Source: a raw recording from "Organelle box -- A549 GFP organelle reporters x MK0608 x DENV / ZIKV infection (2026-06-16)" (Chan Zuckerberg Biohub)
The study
Live A549 human lung adenocarcinoma cells carrying one GFP organelle marker and one mCherry virus reporter are filmed with or without dengue or Zika virus, and with MK-0608 (an inhibitor of viral genome replication) or its solvent DMSO.

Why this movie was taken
It is one of 16 fields of the Zika virus plus DMSO condition (well C4, no antiviral); other wells give uninfected and MK-0608 comparisons. Top left: GFP-SEC61B, marking endoplasmic reticulum (maximum projection, perhaps not the whole cell depth). Top right: label-free phase, one plane. Bottom left: mCherry pAL17, a ZIKV translocation sensor; from general knowledge, such sensors are anchored in the endoplasmic reticulum and are designed to move to the nucleus when cut by viral protease. Bottom right: merge, GFP green, mCherry magenta. Spinning-disk confocal, 0.353 µm per pixel. Only four frames, at 0, 6, 12 and 18 h after the first; filming began a few hours after virus was added (exact time and dose not given). Cells can move, divide or detach unseen between frames. Gamma 0.7, fixed contrast; the brightest parts can saturate. No correction for bleaching, drift or focus.

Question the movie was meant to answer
In a well given Zika virus without antiviral, do the distribution of the sensor, the SEC61B-marked endoplasmic reticulum and the cells' appearance change over 18 h, and if so, when and in which cells?

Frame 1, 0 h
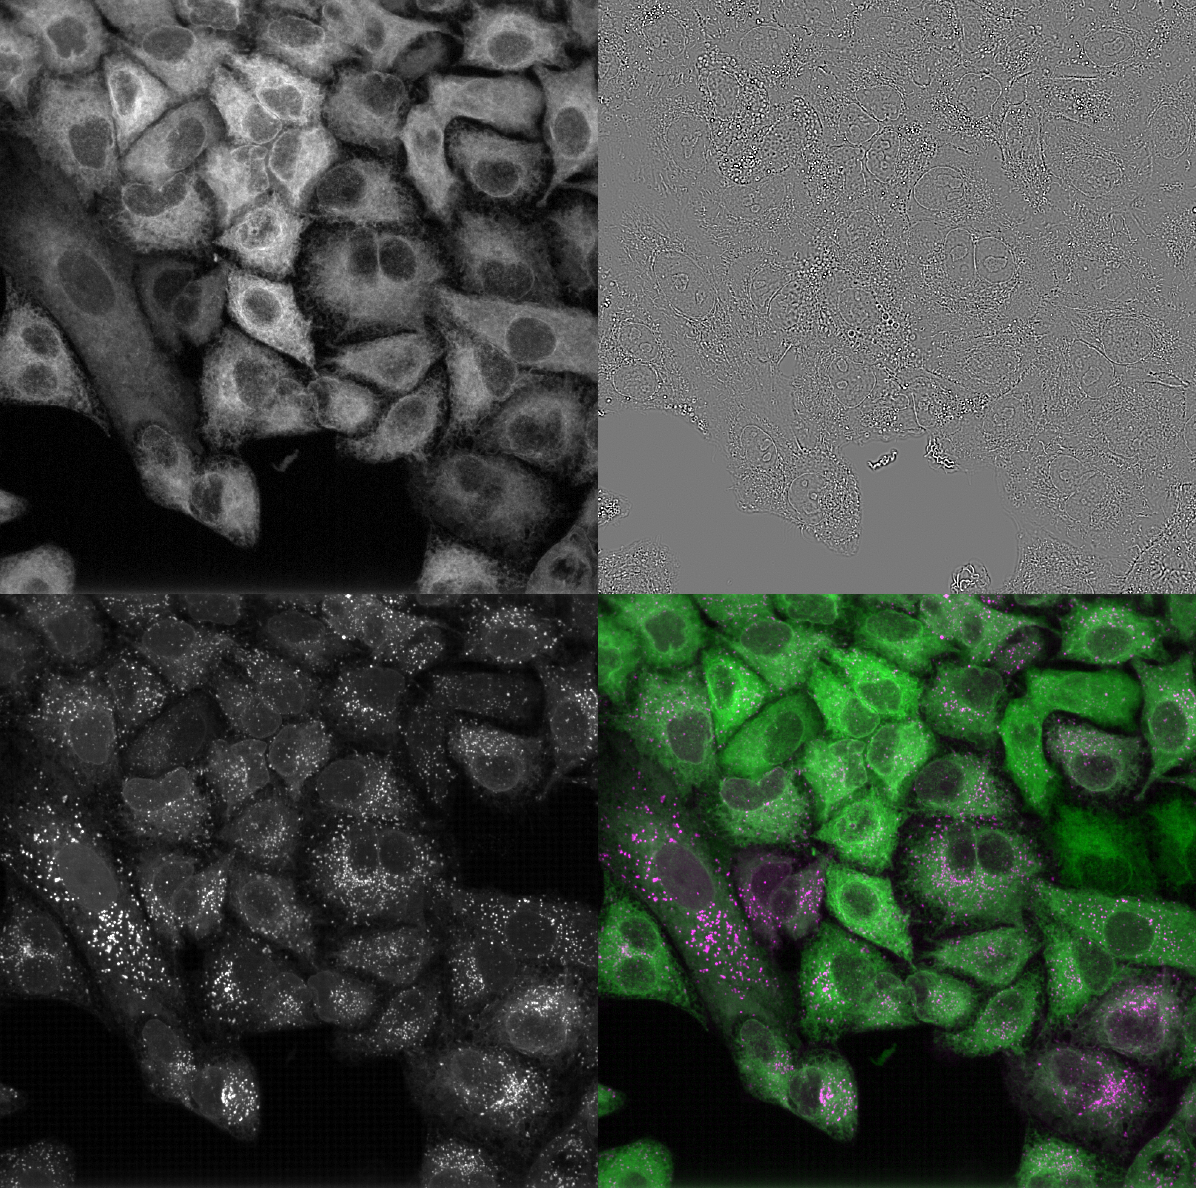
These A549 lung epithelial cells carry an endoplasmic reticulum (ER) that Zika virus would have to take over. SEC61B belongs to the translocon, the channel through which ribosomes thread new proteins into the ER, and flaviviruses are known to make their polyprotein there and fold the membranes into replication sites. The viral protease NS2B-NS3 works on the ER's cytosolic face, so cutting the tethered sensor should free mCherry to enter the nucleus. With only DMSO present, nothing blocks genome replication.

At this point most cells look uncommitted. SEC61B marks a fine network reaching the cell edges and a nuclear envelope rim, without an obvious dense perinuclear mass, though expression varies between cells. Sensor faintly outlines the ER and many nuclear envelopes, and most nuclei are no brighter than their cytoplasm. The long cell beside the gap has a faintly filled nucleus, which could be early cleavage or out-of-focus signal. Many cells also hold bright sensor puncta, probably mCherry accumulating in lysosomes, which should not be read as infection. A few cells at the right have almost no sensor and cannot report. The cells remain spread and attached, so any infection is either too early to show or absent; this frame cannot say which.

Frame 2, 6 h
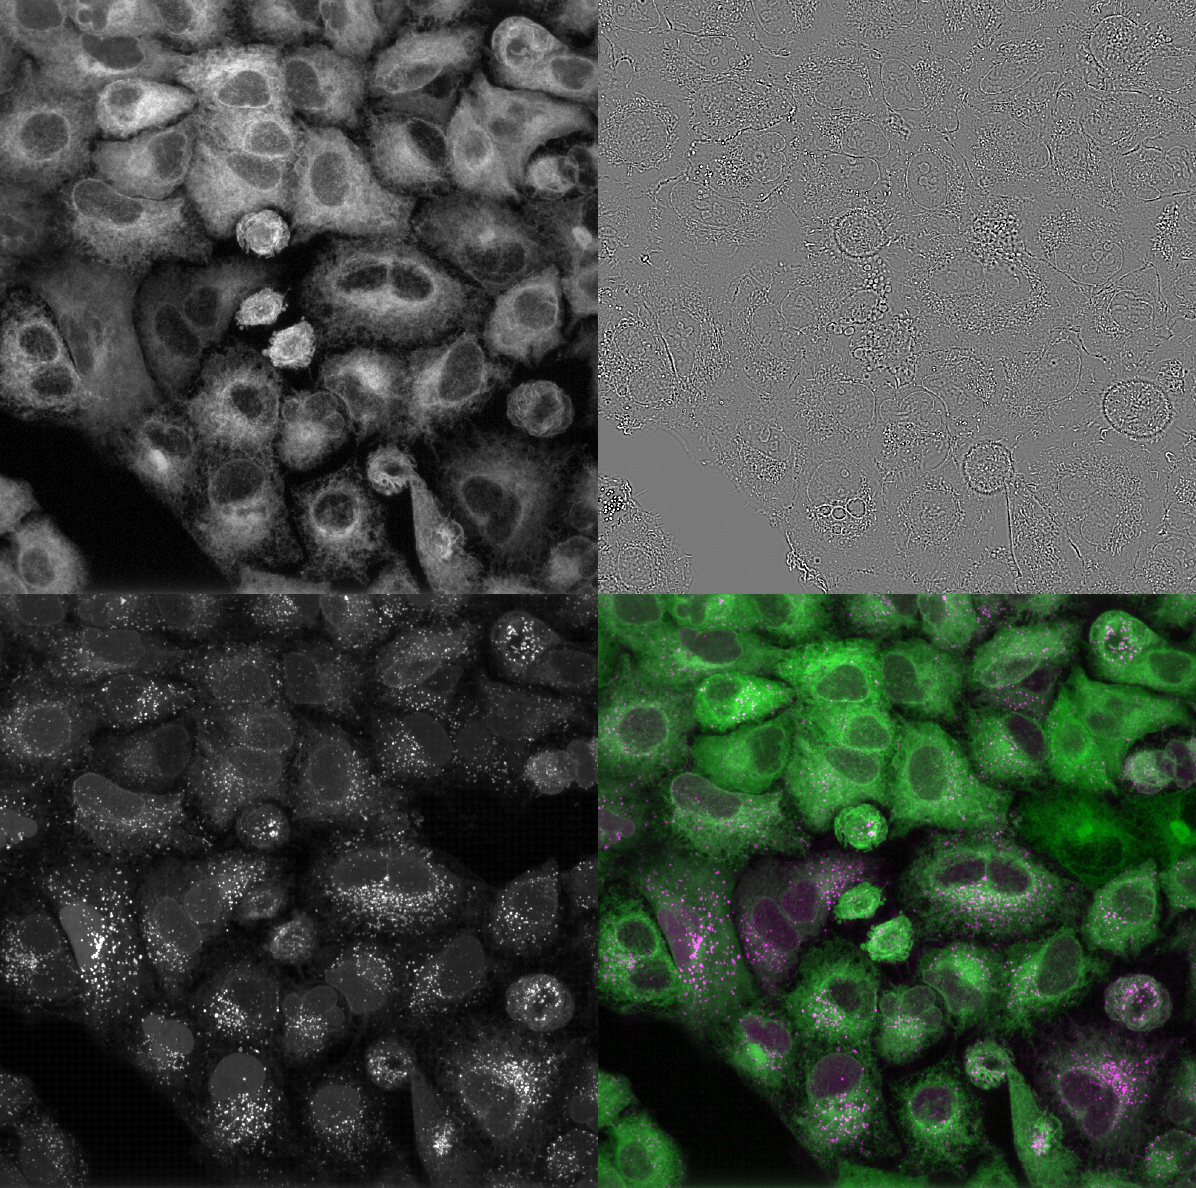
Some cells now appear to have crossed from exposure to active infection: their sensor has moved into the nucleus, as expected once NS2B-NS3 is made and cuts the tether. Sensor evenly fills nuclei in a cell at the gap edge, a nearby cell with a lobed nucleus and scattered others, and more faintly the paired nuclei beside the long cell. The long cell's own nucleus is about 1.5 times brighter, strengthening the early-cleavage reading. Many neighbours keep little nuclear sensor, so infection is asynchronous.

The ER is reorganising in fewer cells. SEC61B forms a dense patch against the lobed, sensor-filled nucleus, probably membrane gathered around replication sites. A similar patch in a right-hand cell with almost no sensor suggests infection the reporter cannot show. The sensor-filled gap-edge cell also holds a few vacuoles about 5-6 µm across in phase. ER-derived vacuoles are known in Zika infection (PMC6971992), but SEC61B outlines no matching rims here, so their origin is open.

Several cells have rounded up. Those with a SEC61B-poor centre are probably dividing; two small, compact cells could be new daughters or dying, so rounding alone is not evidence of viral damage.

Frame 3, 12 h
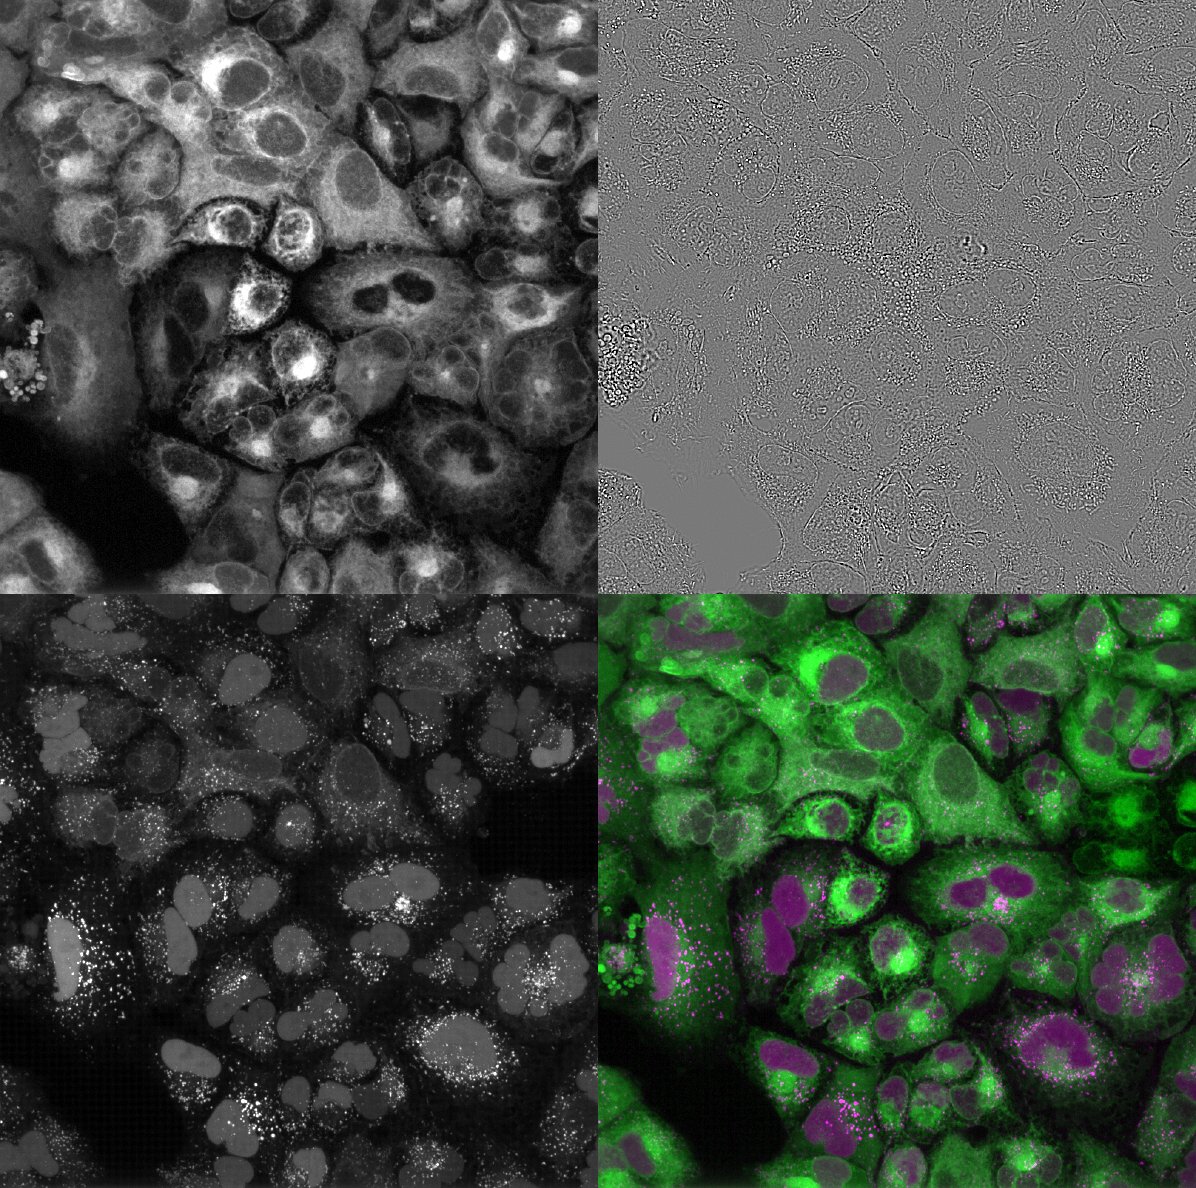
Reporter activation has gone from scattered cells to most of the field between 6 and 12 h, presumably as NS2B-NS3 accumulates in cells that were lagging. Sensor now fills most nuclei, including both nuclei of the large binucleate cell, where it rose about 2.6-fold. A minority still keeps nuclear sensor low: upper-central cells, including a triangular one, and upper-left cells, including a pair with lobed nuclei.

ER remodelling is catching up with cleavage: SEC61B is condensed beside many nuclei. In other cells, Zika packs SEC61B-marked ER into dense tubules at sites of viral RNA (PMC7708840). The sensor-poor cells at the right share these masses, supporting infection their reporter cannot show. Some nuclei curve around a mass and may be pushed aside by it, but the lobed pair has none, so this cannot explain every lobed nucleus.

Cell division continues. The two compact cells have spread, making daughters likelier than death, and the rounded cell above them has probably given two more SEC61B-bright daughters. A rounded cell at the right appears replaced by a large cell with nuclear lobes ringing its centre, perhaps after failed division. At the left edge, a rounded cell is studded with SEC61B-bearing blebs; it may be dying or blebbing transiently. The earlier vacuoles are no longer evident.

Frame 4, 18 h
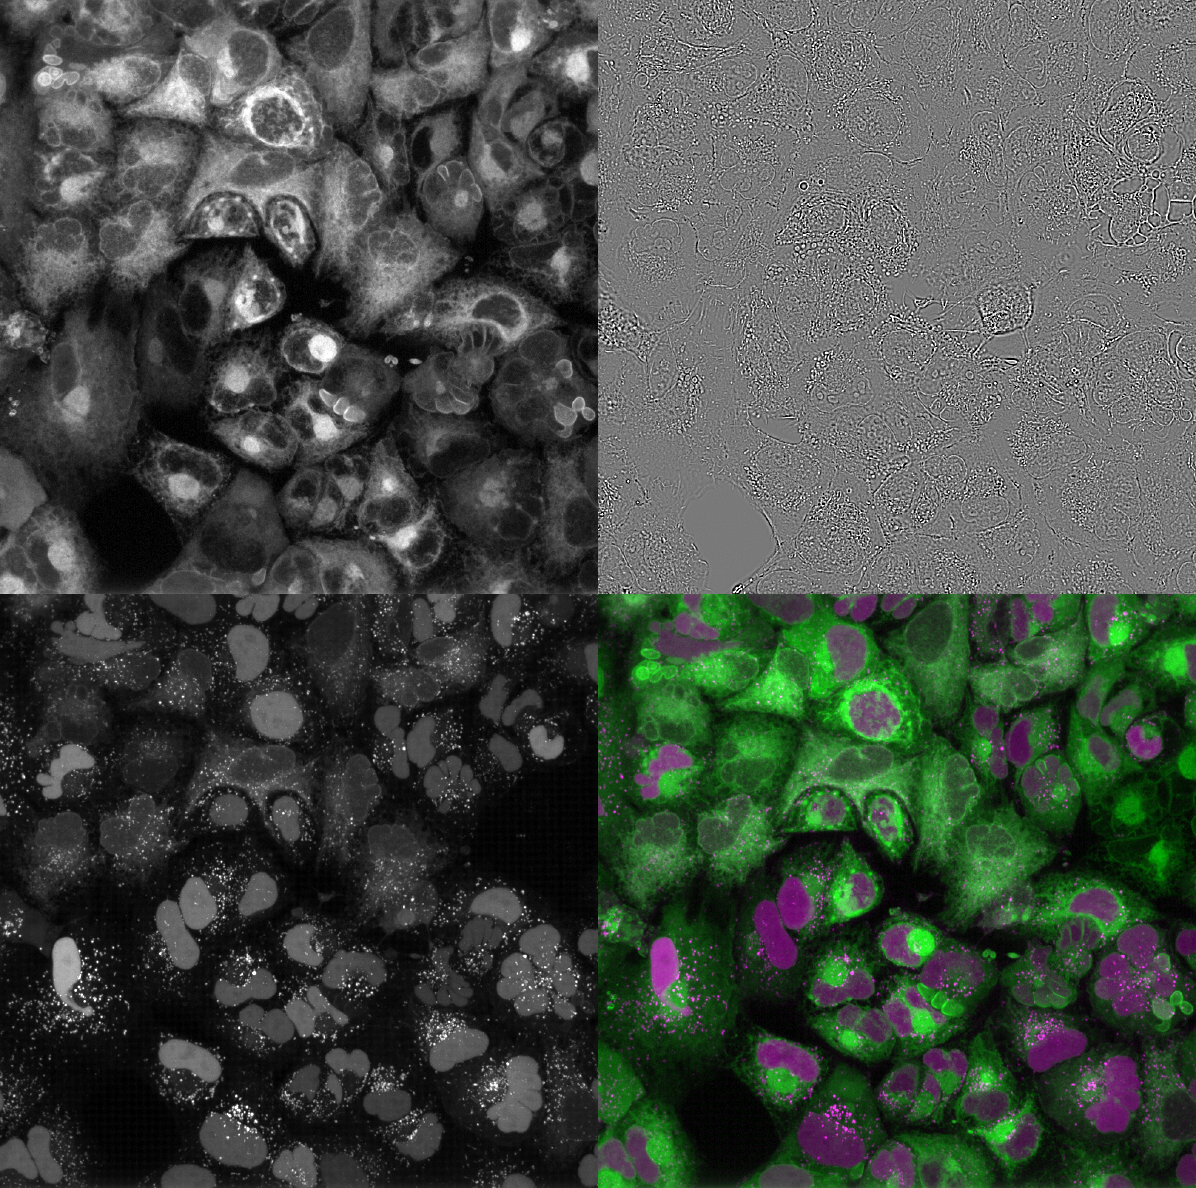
Infection is now mostly deepening in cells already committed, and the sheet has stopped closing its gap. Nuclear sensor rose about 1.4-fold further in the long cell and 1.2-fold in the paired nuclei beside it. The long cell shows the order best: its nucleus held sensor by 6 h, but only now does SEC61B form a compact mass against it, so sensor release preceded obvious ER condensation there. Below the central gap, other ER masses have rounded into dense balls, probably gathered membrane around replication sites.

A minority still holds out, including the lobed-nucleus pair at the left. Where the triangular cell was, two cells with lobed nuclei, low nuclear sensor and fine ER now sit, possibly its daughters.

The binucleate cell's spread body and paired nuclei are gone, leaving a gap beside a rounded cell in phase, so it probably rounded up or detached. A granular body with few blebs occupies the left-edge blebbing cell's place, so that cell's death is not established. New clusters of smooth SEC61B-rimmed bodies, about 4-7 µm long, are probably blebs or cell fragments. In the sensor-poor right-hand cells, SEC61B-lined chambers surround a retained ER mass and phase outlines are coarse and angular, perhaps vacuoles with some retraction. This fits viral damage, but these frames cannot establish the cause.

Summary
These A549 cells carry two views of one organelle. SEC61B, part of the protein-import channel, marks the ER; the ER-anchored sensor should release mCherry to the nucleus when Zika protease cuts it. At 0 h, SEC61B forms a fine network, and most nuclei are no brighter in sensor than their cytoplasm. By 6 h, sensor fills scattered nuclei, and SEC61B is condensed beside a few. By 12 h, most sensor-bearing cells in the centre and lower field have filled nuclei, and many have dense juxtanuclear ER, probably membrane gathered around replication sites. By 18 h, some masses are compact balls and filled nuclei are brighter, yet an upper-central and left-hand minority keeps low nuclear sensor and fine ER. The long cell gives the clearest sequence: sensor release by 6 h, an obvious ER mass only at 18 h. This order is not general; in another field of the same well, several cells show both by 6 h. Cells also round and divide. The binucleate cell's loss of spread form by 18 h suggests limited death or detachment; the blebbing cell at 12 h is ambiguous.

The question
Largely answered. The sensor moves to the nucleus in scattered cells between 0 and 6 h and in most reporting cells by 12 h, with little further spread by 18 h. ER condensation is sparse at 6 h, widespread at 12 h and most compact at 18 h, including in right-hand cells with too little sensor to report. Neither change appears in two uninfected DMSO fields: no measured nucleus exceeds 1.5 times its surrounding cytoplasm in sensor at any time. In two Zika fields given MK-0608, both changes are weak or rare at 12 h but common by 18 h, so the drug delayed rather than abolished them. That ties them to infection and suggests dependence on genome replication, with replication incompletely blocked. Cell appearance changes less clearly. Rounding at 6 h includes probable division, and the sheet remains largely attached, but its gap stays open while the uninfected sheets grow almost closed. With one well per condition and six-hour gaps, exact timing and some identities remain uncertain.

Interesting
1. Lobed and clustered nuclei become common by 12 h, even in cells with low nuclear sensor and fine ER, so ER masses cannot be the general cause. Multinucleate cells already occur in uninfected fields, so faulty division is partly a baseline trait; Zika can also cause extra centriolar foci and multipolar spindles in some other cell lines (PMC5303270). I am confident of the shapes, not the cause. Test: image a DNA marker every few minutes, with uninfected and unilluminated controls.

2. Resistant-looking cells neighbour one another at 18 h. They could share ancestry, have met virus late, or be protected by interferon. The grouping is moderately clear, but rests on one field. Test: stain viral RNA and interferon-response proteins, and repeat with a JAK inhibitor.

3. Smooth, oval, SEC61B-rimmed bodies without sensor cluster on cells at 18 h. Another field of the same well has a similar pair attached to a cell by a stalk, I noticed none in two uninfected fields, and phase shows only faint smooth outlines. Blebs or cell fragments are therefore likelier than yeast, though well-specific contamination is not excluded. Test: film them every few minutes with membrane and apoptosis dyes.

